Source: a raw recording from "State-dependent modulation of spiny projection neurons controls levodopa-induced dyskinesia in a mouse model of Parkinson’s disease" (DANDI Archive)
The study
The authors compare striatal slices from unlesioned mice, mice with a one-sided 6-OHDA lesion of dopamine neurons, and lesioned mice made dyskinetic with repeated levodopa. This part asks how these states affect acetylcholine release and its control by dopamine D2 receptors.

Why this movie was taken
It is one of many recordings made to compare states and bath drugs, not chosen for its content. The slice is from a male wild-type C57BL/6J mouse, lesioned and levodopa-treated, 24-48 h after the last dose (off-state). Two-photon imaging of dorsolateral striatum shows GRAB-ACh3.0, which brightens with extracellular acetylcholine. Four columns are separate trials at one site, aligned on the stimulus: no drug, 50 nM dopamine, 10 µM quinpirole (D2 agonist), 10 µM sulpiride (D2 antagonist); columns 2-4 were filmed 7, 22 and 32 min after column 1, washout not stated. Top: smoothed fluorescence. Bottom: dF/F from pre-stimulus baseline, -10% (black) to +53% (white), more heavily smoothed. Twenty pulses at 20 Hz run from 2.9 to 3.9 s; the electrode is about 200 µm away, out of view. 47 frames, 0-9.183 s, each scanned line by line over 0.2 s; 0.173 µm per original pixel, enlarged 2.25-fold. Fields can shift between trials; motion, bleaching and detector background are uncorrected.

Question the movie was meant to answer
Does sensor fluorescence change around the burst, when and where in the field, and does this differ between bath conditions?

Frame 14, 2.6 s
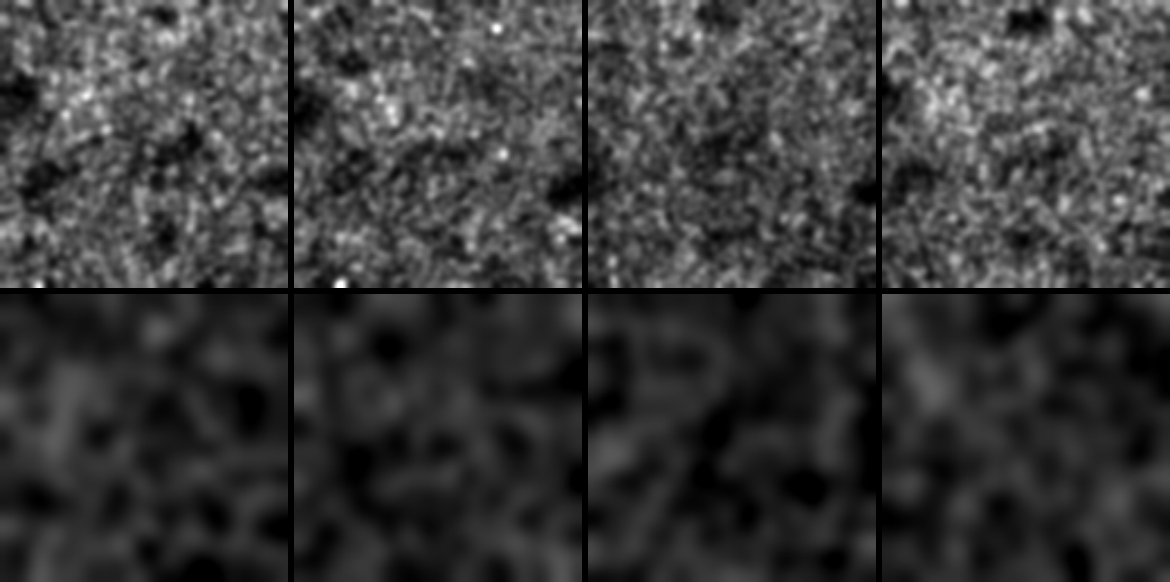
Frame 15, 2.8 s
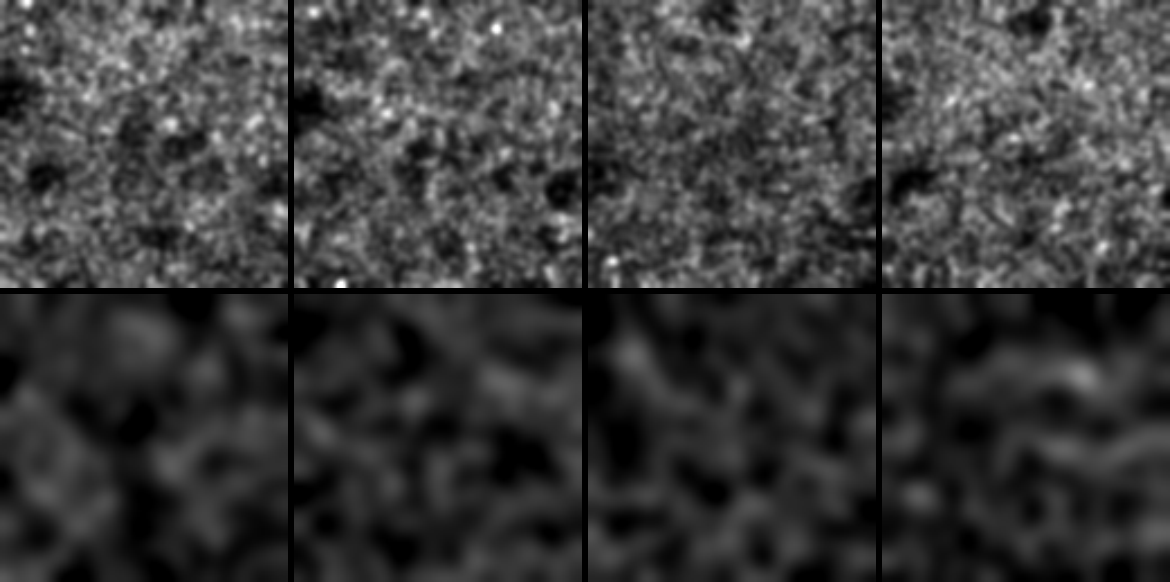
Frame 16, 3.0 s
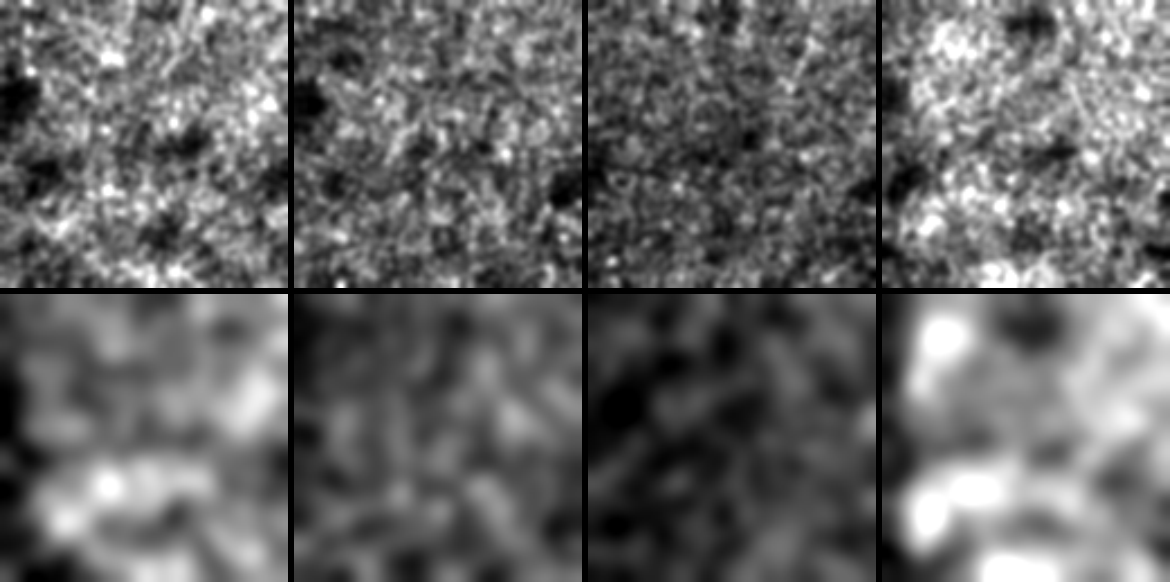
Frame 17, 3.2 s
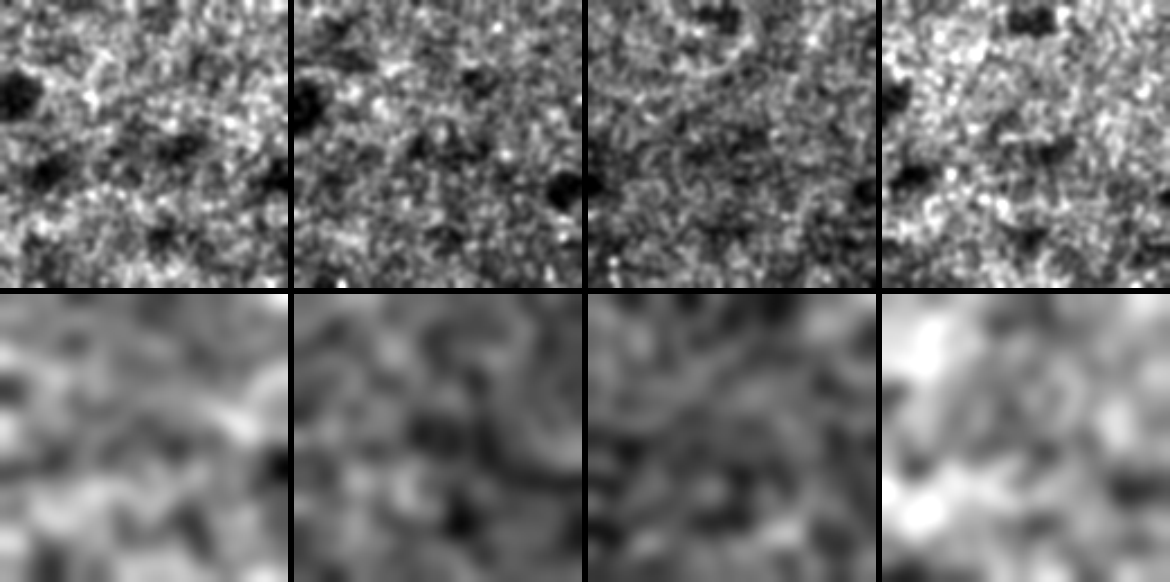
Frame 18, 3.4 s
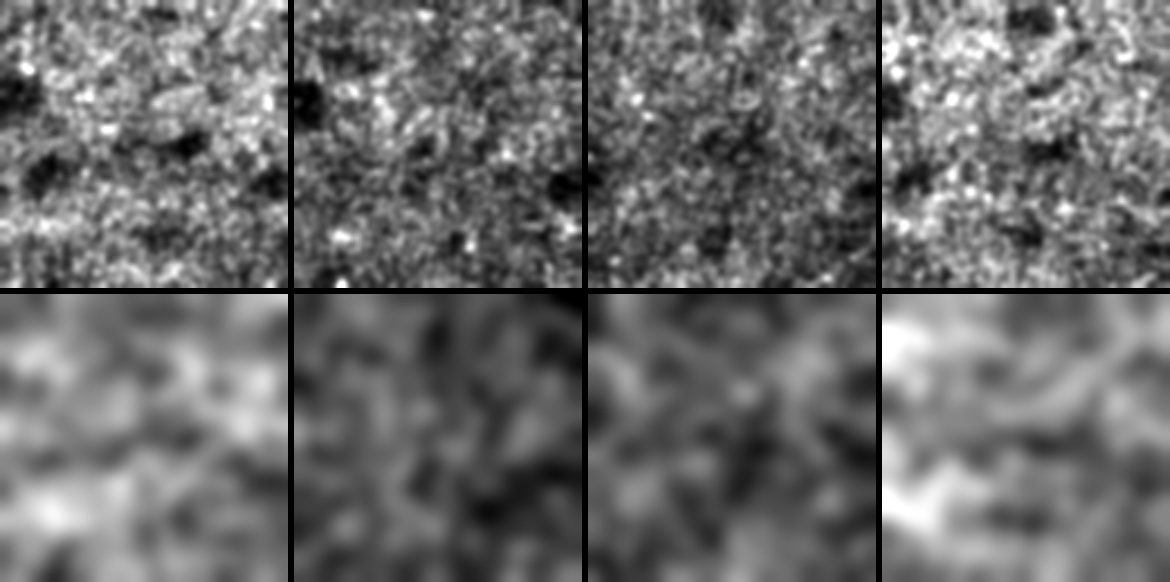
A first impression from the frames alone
Quinpirole delays the response by about two to three pulses, then it matches dopamine. Seen: at 3.0 s quinpirole stays near baseline through about half the scan and rises only in the part scanned last. At 3.2 s it is about 13 points across the field, level with dopamine, which had already reached about 11 points in the 3.0 s scan. The two D2 conditions thus differ in onset, not later size. Inference: strong D2 activation may make cholinergic terminals fail on the first pulses and then facilitate, acting as a high-pass filter that spares burst transmission. Gβγ block of calcium channels that is relieved by repeated depolarisation could do this. The notes report the same onset order in two other dyskinetic slices. There is one trial per drug and carry-over is possible.

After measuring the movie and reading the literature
D2 drug removes the burst's first acetylcholine surge
In one trial from each of five brain slices (two healthy, one parkinsonian, two dyskinetic mice), a dopamine D2 drug removed the large acetylcholine surge that normally opens a 20 Hz burst, leaving a signal that built up over about 0.1 s.

What could not be tested comes first. These files hold one trial per drug in a fixed order, with no blockers, dose series or same-slice single pulses. The mechanism is therefore inferred.

At 20 Hz, striatal acetylcholine normally surges on the first pulse and later pulses add less. The first reader saw quinpirole, a strong D2 agonist, delay this response, which then matched the one in dopamine.

The delay is real. Frames are scanned left to right over 0.2 s, so image columns act as a clock. At 33-116 ms of the first stimulated frame, quinpirole gives 1.0% (null SD 0.8) and dopamine 11.3%; half-rise is 143 against 20 ms. Because time is read from position, a spatial gradient might mimic a ramp. It does not explain this one: the delay appears in all three row thirds of the main field and survives masking and gain correction.

Slowing repeats in 4 of 4 other burst movies, including two unlesioned ones, so it is not specific to dyskinesia. Shrinking the other drug traces to quinpirole's size never reproduced its weak early signal, in 13 of 13 comparisons across five movies. Two parts of the claim do not repeat: near-complete early failure is seen in 1 of 5 movies, and the match to dopamine in 1 of 3. The contrast with dopamine is also weak in the lesion-only movie.

The proposed mechanism is partly supported. Using a single-pulse kernel from another mouse, the first-to-later pulse ratio is lowest under quinpirole in 5 of 5 movies: -0.22, 0.80, 1.13, 1.85 and 1.26, against at least 2.5 in other baths. The absolute values depend on the kernel. In the main movie a missing first pulse is needed with 12 of 12 kernels; in the other four movies none is needed in 44 of 48 fits. Pulse two is then already as large as later ones in the main movie, so a delay of two to three pulses and progressive facilitation are not shown. Nor is facilitation excluded.

My reading is that D2 activation suppresses the first pulse most, probably by lowering release probability, and so removes depression within the train. Excitatory recruitment of cholinergic cells remains open, and Gβγ unblocking is untested. Sulpiride, filmed last, restores the fast onset, which argues against run-down.

The source paper reports suppression by area, including bursts, with no onset analysis in the text read; fig. S1 may show the slow rise but was unavailable. The nearest principle I opened is adenosine as a high-pass filter in piriform cortex. What is left as new is the same principle for D2 control of striatal acetylcholine: a new case of a known kind.

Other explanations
(a) True facilitation or Gβγ unblocking as a high-pass filter. For: main movie needs a missing first pulse with 12 of 12 kernels; with short kernels rec_16137398, rec_16137359 and rec_16137357 also prefer one (2, 1 and 1 of 12). Against: no missing pulse is needed in 44 of 48 fits of the other four movies; in the main movie pulse 2 already equals later pulses (6.1±1.7 vs 5.9±0.4). About 25% as a needed ingredient; molecular cause untested.
(b) Burst-driven recruitment of cholinergic cells through excitatory inputs. For: field stimulation, and no synaptic blocker is named in the imaging Methods read. Nothing here tests it. About 20%; may coexist.
(c) Slow sensor binding at low acetylcholine. For: quinpirole signals are small; my scaling test assumes a linear sensor. Against: dopamine of equal later size rises fast in the main movie, and a small single-pulse dopamine response is prompt. About 7%.
(d) Scan position, projection or averaging, field shift, dark somata. Time is read from position, so a spatial gradient could mimic a ramp. Against: present in all three row thirds in the main movie, survives masking and gain correction there, and frame 17 is raised across the field. Thirds are uneven in rec_16137356 (3.7, 11.7, 5.8%). About 4%.
(e) Run-down, carry-over or trial variation. Sulpiride, filmed last, restores the fast onset, and two of five movies had no dopamine step. Trial variation could explain the complete first-pulse failure and the match to dopamine, each seen in one movie. About 5% for the shared effect.

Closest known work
Nearest opened in the same system: PMC12674127 (source): same recordings and drugs, suppression by area; no onset or per-pulse analysis in the text read. 
Nearest opened in principle: PMC6369103: adenosine in piriform cortex cuts the first pulse by about 80% and makes trains more facilitating, named a high-pass filter; different transmitter, receptor, tissue and readout. 
What is left as new: first-pulse-selective suppression by a D2 agonist of striatal acetylcholine during a burst, in 5 of 5 burst movies here.
PMC13449880 (opened): single pulses vs trains in striatal slices, lower dopamine release probability with relief of short-term depression; dopamine release, not D2 control of acetylcholine.
PMC11616140 and PMC9363114 (opened): D2 control of striatal acetylcholine in vivo; no pulse-resolved slice data in passages seen.
PMC11389781 (abstract opening only): voltage-dependent Gβγ control of CaV2.2. 
PMC5972806 (abstract opening only): D2-type suppression of calcium current and release in a snail interneuron.
Nine searches found no pulse-resolved D2 and striatal acetylcholine report; the search covers open PMC titles and abstracts only.

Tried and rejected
Vertical axis as scan time: no onset step. 'Two to three silent pulses': one in 11 of 12 kernels, two in 1. Equal size to dopamine as a rule: fails in 2 of 3 movies. Scaling other baths down to mimic quinpirole: fails in 13 of 13 comparisons. Clipping (0.4% or less of top-row pixels), dark areas and spatial gain: do not explain it. Dyskinesia-specific effect: rejected, also in 2 of 2 unlesioned and 1 of 1 lesion-only movies. My first wording 'equal pulses, no facilitation' was narrowed because the ratio depends on the kernel.

